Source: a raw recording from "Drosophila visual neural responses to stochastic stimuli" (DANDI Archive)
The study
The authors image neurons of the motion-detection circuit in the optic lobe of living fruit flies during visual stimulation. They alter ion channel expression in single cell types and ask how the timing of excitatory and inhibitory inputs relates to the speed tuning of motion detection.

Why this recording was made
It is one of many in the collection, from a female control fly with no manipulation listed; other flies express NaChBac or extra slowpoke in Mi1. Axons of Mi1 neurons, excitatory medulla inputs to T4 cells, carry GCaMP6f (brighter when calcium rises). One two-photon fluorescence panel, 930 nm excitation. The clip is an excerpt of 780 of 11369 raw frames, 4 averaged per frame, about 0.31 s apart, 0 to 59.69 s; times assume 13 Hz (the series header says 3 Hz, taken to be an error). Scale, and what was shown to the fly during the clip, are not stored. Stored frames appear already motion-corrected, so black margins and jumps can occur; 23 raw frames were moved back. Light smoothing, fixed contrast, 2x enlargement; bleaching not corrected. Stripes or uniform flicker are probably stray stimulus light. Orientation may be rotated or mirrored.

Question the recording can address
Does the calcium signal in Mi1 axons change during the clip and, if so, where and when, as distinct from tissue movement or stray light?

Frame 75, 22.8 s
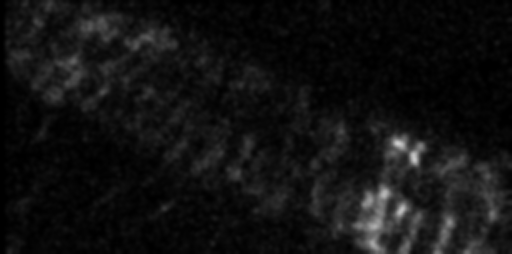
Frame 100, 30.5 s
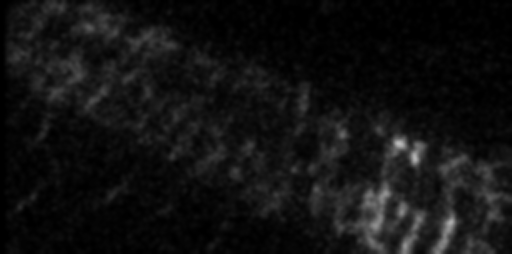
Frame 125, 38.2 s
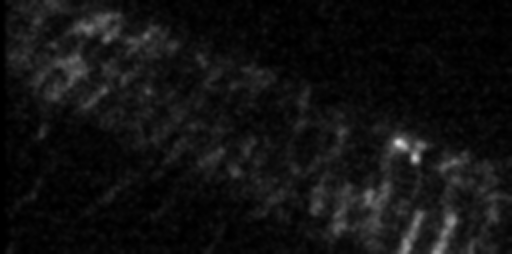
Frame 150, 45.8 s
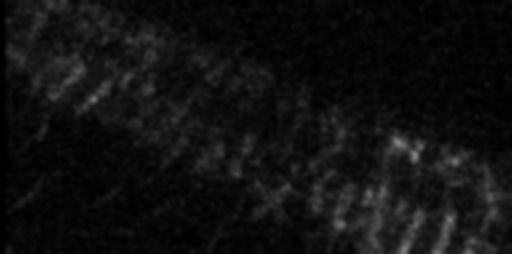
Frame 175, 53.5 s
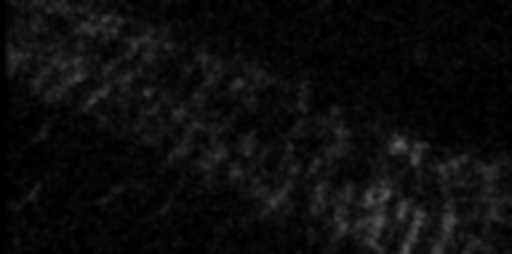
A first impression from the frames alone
Mi1 columns seem more coherent in bouts when the surround flickers and less so in steady intervals. Seen: the surround fluctuates at about 19.1-24, 28.9-33.5, 39.4-43.7 and 48.9-53.5 s and is steady in between, so the two states alternate about every 5 s. In fluctuating bouts the swellings, deep segments, thick axons and opposite end mostly flare together (22.5, 28.9, 39.7, 52.0 s). In steady intervals activity is more staggered: thick axons flare at 36.0 s while deep segments stay weak, the long opposite-end process brightens at 45.8 s, and outer terminals, ring arbor, thick axons and swellings peak one after another at 55.1-57.8 s. The separation is incomplete, since 37.2 s is shared in a steady interval. Inference: two stimulus types may alternate, one changing overall light and one changing spatial pattern at constant mean light. That would let one recording compare common and local drive of the same axons.

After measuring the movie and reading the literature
Flickering light weakly synchronises fly Mi1 axons
Stray stimulus light alternates about every five seconds between flickering and steady; Mi1 axons were more synchronised during flicker in two of five usable flies, only weakly and uncertainly so in the fly of this clip, as expected if flicker is a shared input.

First, what speaks against the finding. In this fly the change in column coherence is weak: all circular-shift tests and 15 of 20 block-permutation variants are not significant. What the fly saw is not stored, so the two-stimulus idea cannot be tested directly, and the source Methods could not be opened.

Mi1 neurons carry local brightness increases into the motion circuit. Light that changes everywhere at once should drive all columns together. The first reader saw the axons flare together when the dark surround flickers, and separately when it is steady.

The alternation is firm. The surround flickers for about 5 s and is quiet for about 5 s, at nearly equal mean light, in four of four cycles here and in four of five other movies. Removing tissue signal does not abolish it, so stray stimulus light is the simple cause. Frame averaging and motion correction would not make a 10 s cycle, though they can blur it.

Coherence is less firm. Shifting the bouts in time gives 0.50 against 0.45, matched by 23% of shifts. That test is conservative, because some shifts nearly reproduce the real bouts. Permuting whole half-cycles gives 0.41 against 0.34, p 0.029, with one trim; other trims give 0.14-0.39 for the surround-subtracted grid. The sign is always positive. A shared flare at 37.2 s lies in a steady interval, and the reported 55-58 s sequence is not confirmed.

Among the other flies, one control and one NaChBac fly are clearly more coherent during flicker, also after stray light is regressed out; the slowpoke fly leans the same way with too few blocks; the second NaChBac fly does not. So two of five usable flies show it with significance. Surround light in matched flicker blocks predicts axon signal one frame later in main, the control and both NaChBac flies, which favours a visual response over leaked light.

Is the steady half patterned? In one NaChBac fly axons are almost silent there, and local variation falls in three flies, significantly by shift test in one. This favours a plain grey interval. But in this movie and the second control, surround also predicts axon signal in the steady halves, and one NaChBac fly is more active there. A pattern or small light changes remain possible.

The nearest opened paper images Mi1 under full-field flashes and white noise without this comparison, in the passages read. What remains is an expected effect of shared input: ordinary, and of low interest.

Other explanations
1. Steady half carries a spatial pattern at constant mean light (reader's inference), about 20%. For: 36.0 s staggering, steady-half lag in main and the control, more local variation in steady halves in rec_15982431 (88% of cells). Against: near-silent steady halves in rec_15982337; in main local residual is 0.171 vs 0.163, uninformative. 
2. No coherence change in this fly, chance selection of peaks, about 45%. For: 15 of 20 block-permutation variants and all circular-shift tests are non-significant; 37.2 s is shared in steady. Against: all variants positive, test conservative or low in power. 
3. Coherence from imperfectly subtracted stray light, about 10%. Against: regressing the surround out within each block leaves the effect in rec_15983383 and rec_15982337, and lag-1 prediction. 
4. Surround flicker is scattered axon light, under 3%: a check regression, and low dark level during larger tissue signals before 13.5 s. 
5. Motion, bleaching, saturation or processing: motion and saturation small. Averaging four frames blurs flicker faster than 0.31 s and could weaken, not create, a 10 s cycle. The two-dimensional panel shows only part of the columns; the excerpt gives only four cycles. If the header's 3 Hz were right, all times stretch 4.3-fold but the alternation stands.

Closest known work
Nearest opened: PMC13211874 (passages). Same: two-photon GCaMP6f in Mi1, responses to full-field light flashes, ternary white noise on independent bars. Differs: no comparison of column coherence in flicker and steady light in the passages read. Left as new: only that measured coherence difference, an expected result of common drive. 
PMC8371135 (passages): full-field flashes interleaved with an intermediate background and white noise, in Tm9/Tm4; its pairwise correlations compare tuning maps. 
PMC9474608 (source; not openable). PMC4243710 (not in collection). Searches gave no closer paper.

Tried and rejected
My first verdict, 'not real', rested on circular shifts; with a periodic mask these include near-copies of the true labels, so I added whole-block permutation, which changed the reading to weak in main and present in two others. Earlier lag tests: in main flicker halves, circular shifts gave p 0.17 and shuffling p 0.03; block mismatching 0 of 9. Circular-shift lag p for steady halves was discarded because shifted flicker has larger variance. No steady-half lag in rec_15982337 (11 of 44) or rec_15982431 (224 of 265); rec_15983040 too short. Untrimmed grid without detrending gave control rec_15983383 0.14 vs 0.17, the opposite direction; it reverses when each half-cycle is treated alone. Mean-activity difference in main 8%, shift fraction 0.03, per cycle 1.04, 0.99, 1.30, 1.16: weak. rec_15982338 not used for coherence. Large waves when the dark level is low, in main before 13.8 s and rec_15983040 after 26 s, not pursued.

